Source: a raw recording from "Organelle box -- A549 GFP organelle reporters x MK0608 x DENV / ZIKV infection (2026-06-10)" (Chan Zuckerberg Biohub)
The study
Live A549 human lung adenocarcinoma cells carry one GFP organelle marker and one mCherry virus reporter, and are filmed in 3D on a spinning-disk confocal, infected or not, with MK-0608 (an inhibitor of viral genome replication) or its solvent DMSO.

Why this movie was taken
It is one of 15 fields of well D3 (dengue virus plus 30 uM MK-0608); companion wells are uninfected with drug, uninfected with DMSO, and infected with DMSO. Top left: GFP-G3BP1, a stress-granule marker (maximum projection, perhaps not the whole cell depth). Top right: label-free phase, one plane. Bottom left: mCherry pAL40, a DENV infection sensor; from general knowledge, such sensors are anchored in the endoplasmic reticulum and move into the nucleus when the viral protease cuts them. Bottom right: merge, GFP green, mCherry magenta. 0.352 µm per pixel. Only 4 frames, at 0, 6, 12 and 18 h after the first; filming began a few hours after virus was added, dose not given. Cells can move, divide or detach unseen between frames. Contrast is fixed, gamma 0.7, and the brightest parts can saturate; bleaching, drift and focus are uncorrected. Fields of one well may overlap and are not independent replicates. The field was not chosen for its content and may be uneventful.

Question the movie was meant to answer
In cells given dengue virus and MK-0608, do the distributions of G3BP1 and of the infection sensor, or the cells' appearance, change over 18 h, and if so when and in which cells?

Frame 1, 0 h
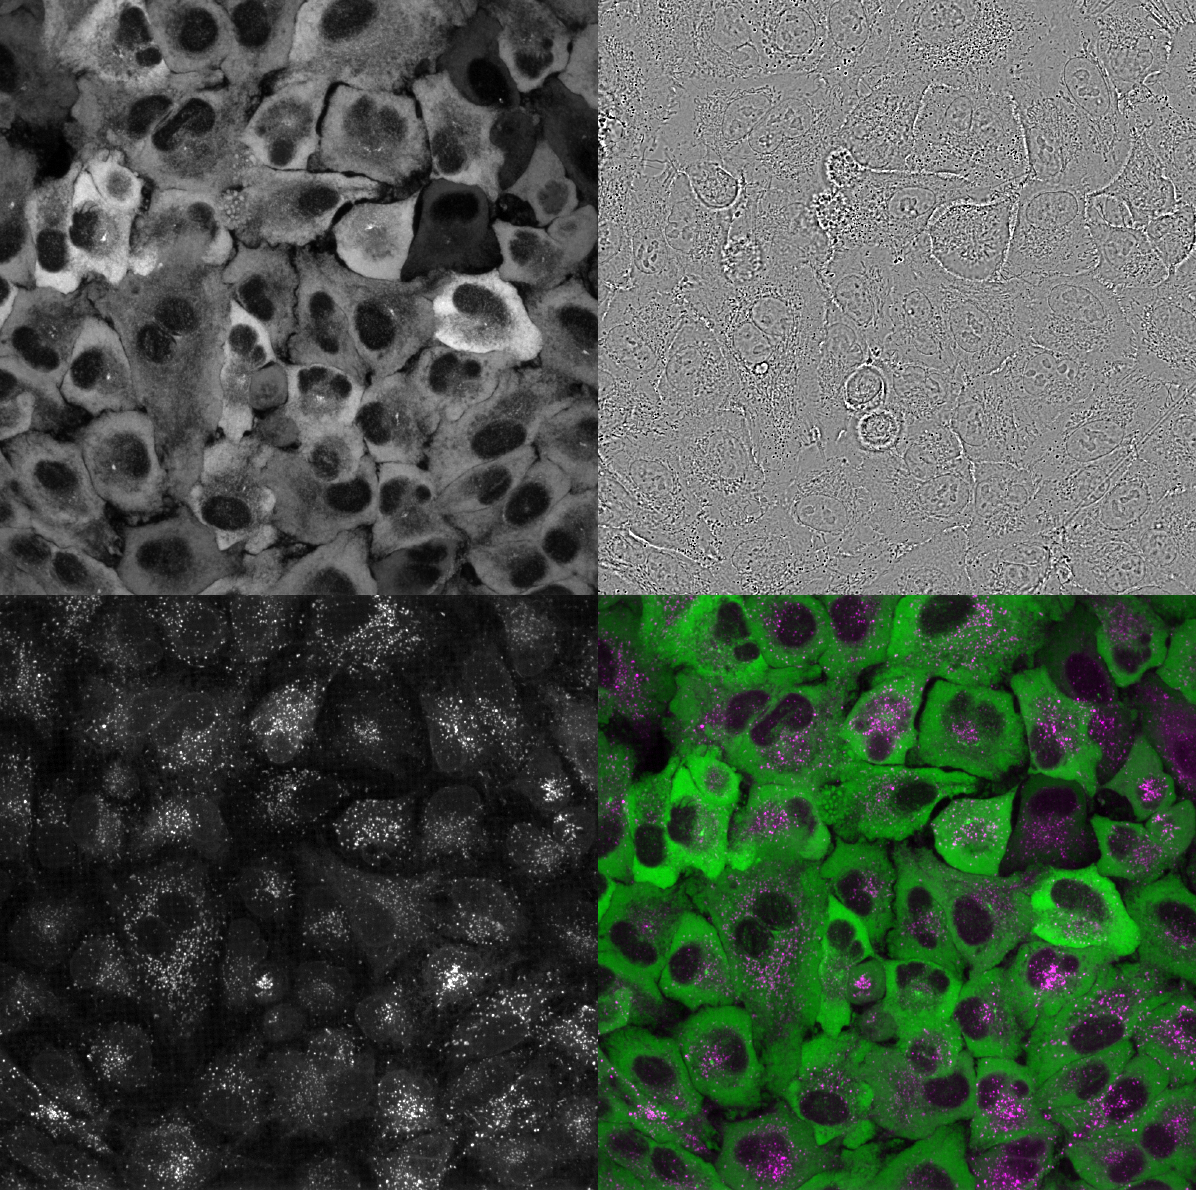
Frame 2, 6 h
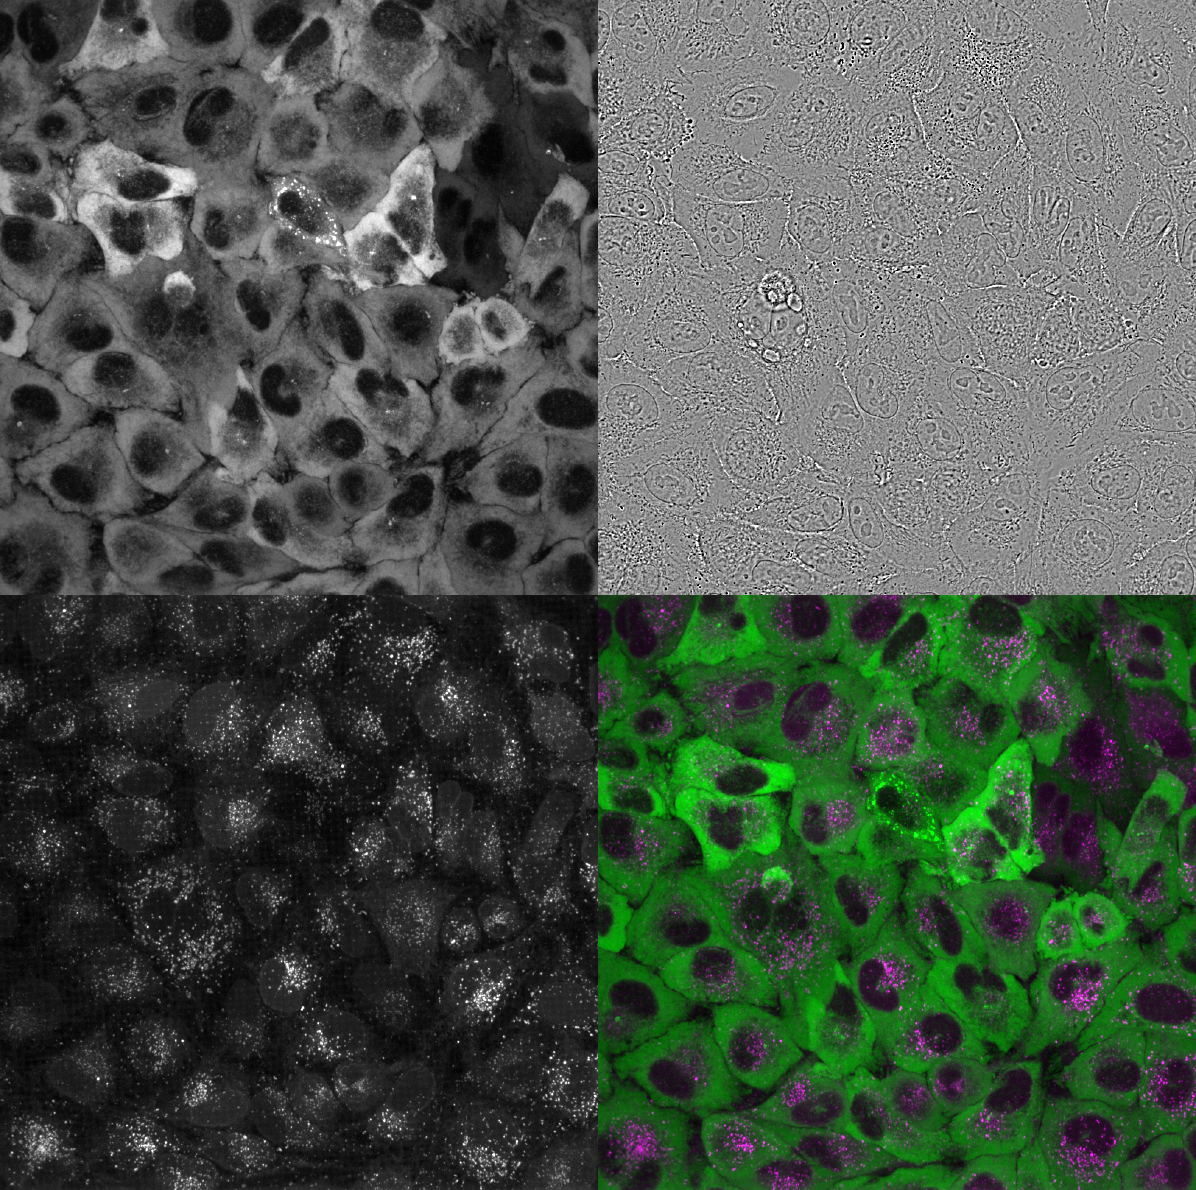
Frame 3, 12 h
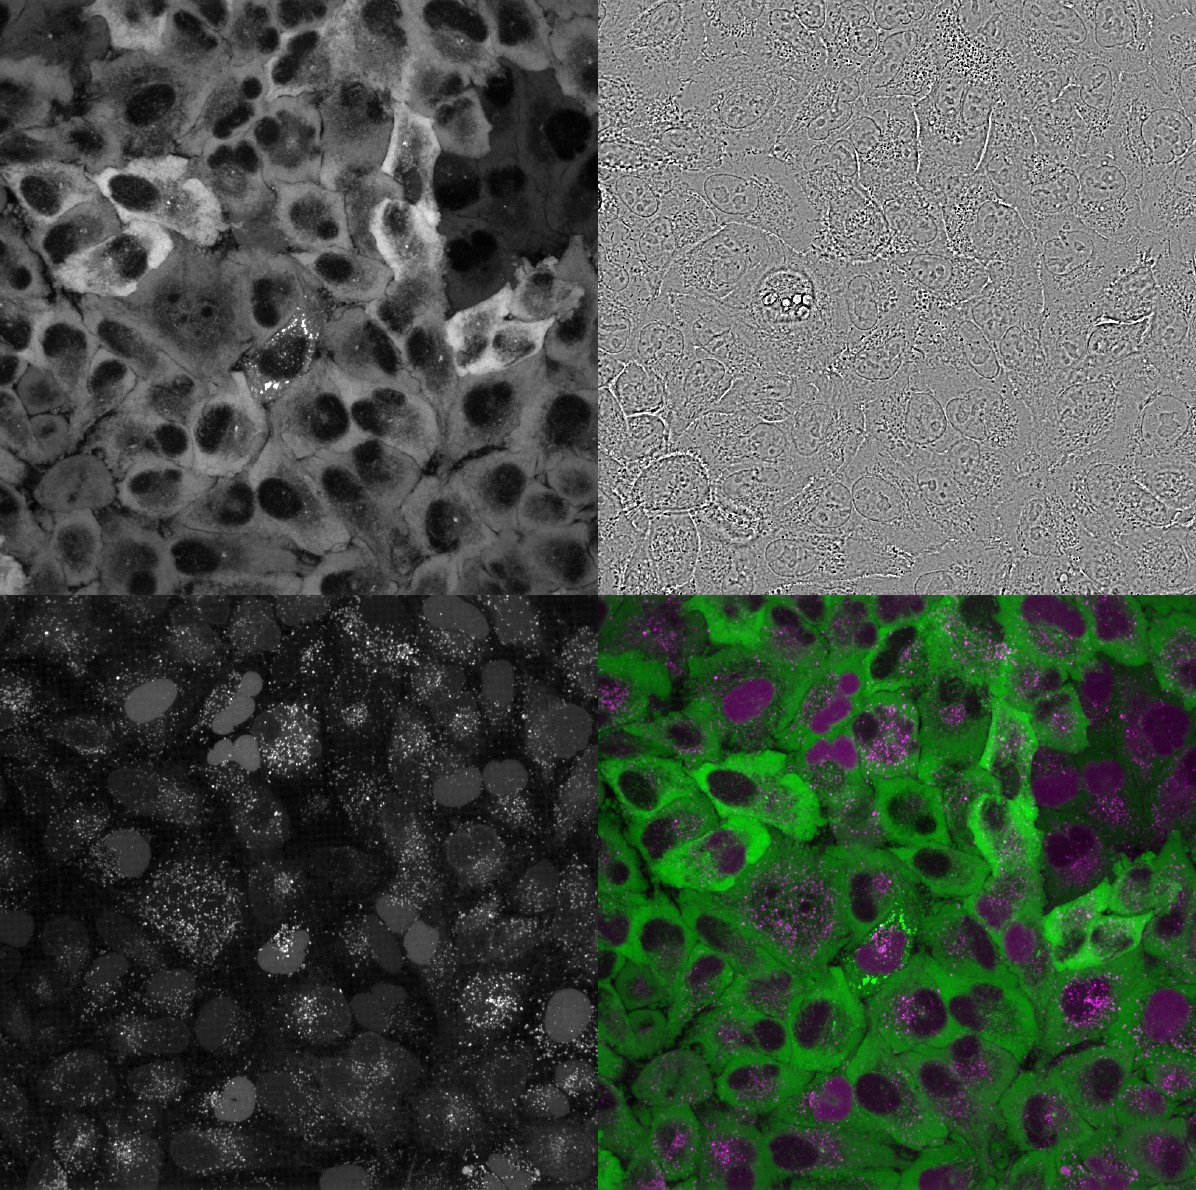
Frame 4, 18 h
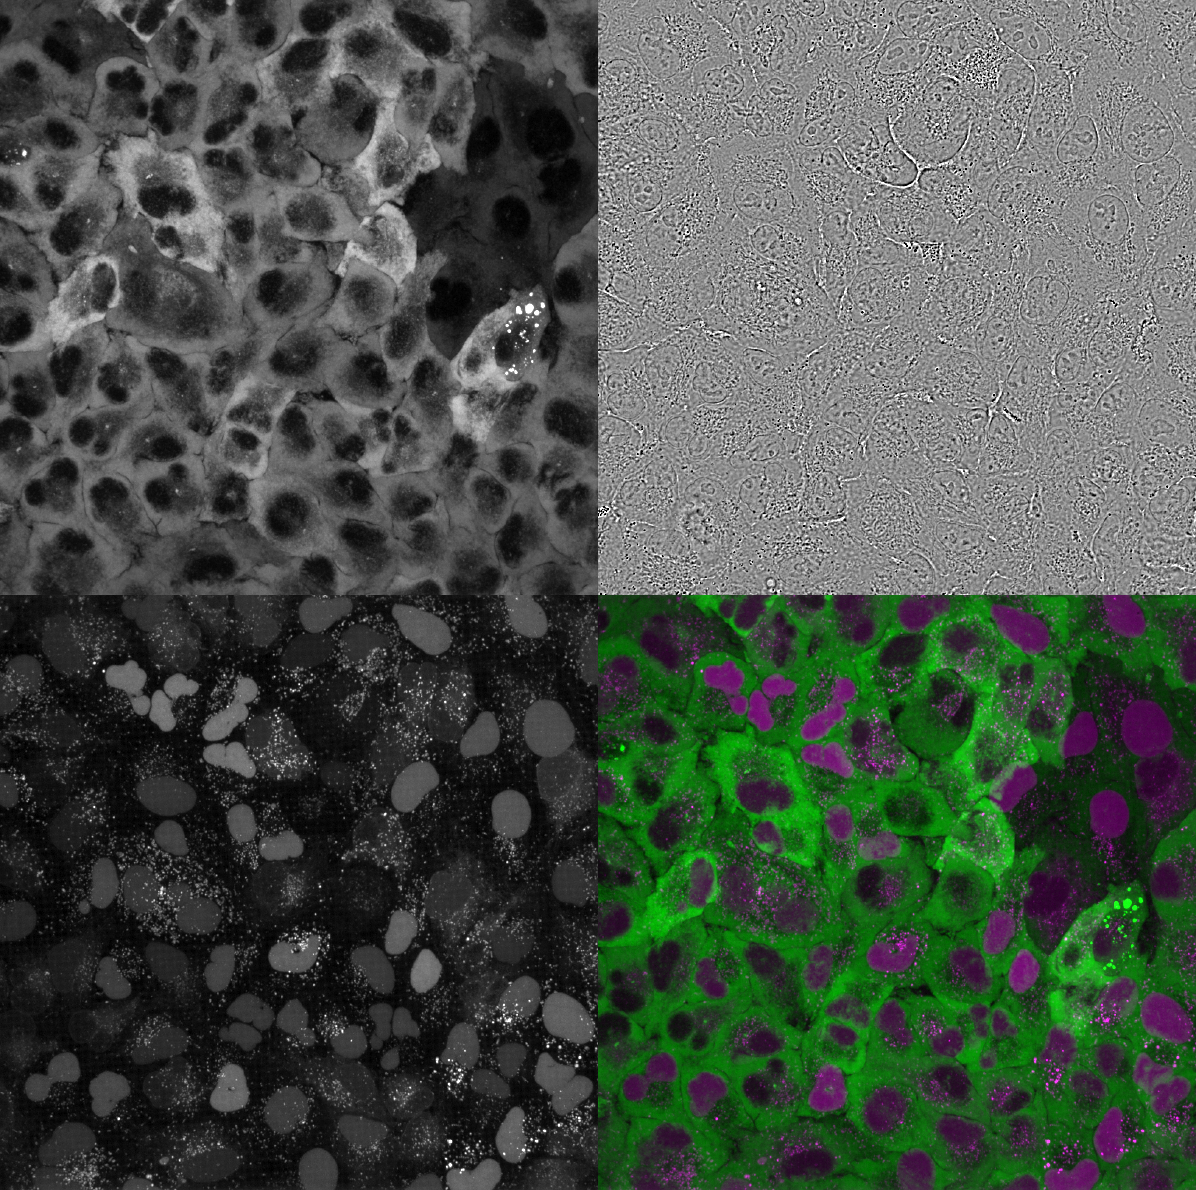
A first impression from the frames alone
Asynchronous G3BP1 condensation in one conspicuous cell per time point, apparently reversible within 6 h. Seen: about one cell at each of 6, 12 and 18 h carries many G3BP1 foci while its neighbours stay diffuse. No granule cell is seen at the 6 h site at 12 h, and the probable 12 h granule cell is diffuse again at 18 h. Known: stress granules can assemble and dissolve with translation arrest and recovery, and flaviviruses can dampen them. Inference: if each pulse is much shorter than 6 h, the rare snapshots could hide that many cells pass through a brief granule phase. Cell identity across the gaps is uncertain, and stress unrelated to infection is not excluded.

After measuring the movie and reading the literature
Stress granules can come and go in cells
In dengue-exposed lung cells given a replication blocker, lone cells show bright stress-granule-like dots, and one well-traced cell had almost none at 6 h, many at 12 h and none at 18 h, a rise and fall already known from other virus-infected cells.

G3BP1 normally fills the cytoplasm; when translation initiation stalls it can gather with untranslated mRNA into stress granules. The first reader saw one granule-bearing cell at each of three times in dengue-exposed, MK-0608-treated A549 cells and suspected short, reversible, widespread pulses.

What cannot be tested comes first. Four frames 6 h apart cannot give pulse length, recurrence or the fraction of cells that ever form granules. There is no second granule marker, no PKR test and one well per condition. And of five granule cells I could follow to a next frame, two were granular both times. The claim of general brief pulses is therefore not supported.

The cells themselves are there: one in each of 3 of 3 frames, none at 0 h. Reversal holds best for one. The 12 h cell has a kidney-shaped nucleus with a bright sensor cluster in its notch, and a matching cell lies within a few micrometres at 6 and 18 h. Its sharp foci number 1, 9 and 0; its mean G3BP1 signal is kept, and its nuclear sensor rises 0.066, 0.158, 0.226. So it outlived its granules. The 6 h cell probably lost its granules too (20, 0, 0), with less certain identity. The 18 h cell was diffuse before and cannot be followed. Elsewhere, a C_3_12 cell goes 2, 8, 1, while a D_3_7 cell goes 5 to 16 as foci enlarge, and another C_3_12 cell goes 18 to 20.

Defocus is unlikely: sharpness is flat across frames and around the 6 h cell. Foci do not match sensor vesicles (detail correlation -0.05 to 0.04). The maximum projection may still miss some depth.

Granule cells occur in 4 of 4 dengue-exposed films, counting this one, and in none of 2 uninfected films, one with drug. This favours infection, though well effects remain. The 6 h cell never shows nuclear sensor; a bystander response, reported for calicivirus, is possible, but its sensor expression is too low to decide.

The record reports none of this. The kind is known: oscillating granules are described for hepatitis C, Newcastle disease and Sendai viruses, and Roth and colleagues cite few sporadically oscillating granules in dengue-infected Huh7 cells. The original 2012 paper could not be opened. What I did not find in print, in a limited search, is a traced on-off episode in an A549 cell under MK-0608 alongside a protease sensor. It is a modest new case of a known kind.

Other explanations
1. Cells swapped or lost between frames, about 10% for A, 35% for B: for, 6 h gaps and migration; against, A's nucleus and sensor cluster, and no dying cell at either site in phase.
2. Infection-independent stress, about 15-20%: for, cell B never shows nuclear sensor, one well per condition; against, 0 of 2 uninfected films have granule cells, one of them with drug.
3. Bystander granules induced by infected neighbours, about 15% for B only: for, sensor-negative, and PMC8976915 reports such granules lost within 20 min of stimulus removal; against, B expresses little sensor, so infection cannot be excluded.
4. Persistent or coarsening granules: fits 2 of 5 followed cells (D_3_7 and one C_3_12 cell), not A. Two episodes with a gap would look the same.
5. RNase L-dependent bodies, or an effect of GFP-G3BP1 expression level: undecidable without a second marker; uninfected bright cells stay diffuse.
6. Projection or focus: the maximum projection may miss part of the depth, so foci could leave the imaged range. Unlikely as the whole cause, since B's surroundings keep their sharpness, but not excluded for a few foci.

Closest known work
Nearest opened: PMC5225315 (Roth 2017, mBio). It says the earlier work found that DENV infection of Huh7 cells 'induced few sporadically oscillating SGs', and itself sees no eIF3B granules in DENV-infected Huh7 cells and suppression of induced ones. Same: dengue, few, asynchronous, reversible granules. Differs: Huh7 and no replication inhibitor; here A549, MK-0608, G3BP1 only.
PMC7552005 (review 2020, opened): recurrent assembly and disassembly in HCV, NDV and Sendai virus under PKR and GADD34. Same: single-cell on-off granules; differs: virus; no second cycle seen here.
PMC3873964 (Ruggieri 2012, the original): tried, not in the open collection, so known only through the two above.
PMC8976915 (opened): paracrine G3BP1 granules in bystanders of calicivirus infection.
PMC13497286 (opened): G3BP1-GFP live imaging in SFV and MHV, granules form and later dissolve.
PMC7307175, PMC13426940: abstracts only. 
Left as new: one well-traced on-off episode in an A549 cell under MK-0608 beside a protease sensor.

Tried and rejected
The median-filter focus count and local texture flagged bright diffuse cells in uninfected films and failed on cell C, so they were rejected; the sharp-focus detector recovers the visible granule cells but gives clusters in 3 of 8 uninfected frames that are not granule cells by eye. Exact granule-cell counts in the DMSO films are not given. Defocus and bleed-through were tested and are not the main cause. A folder named other8 was present but could not be viewed and was not used.

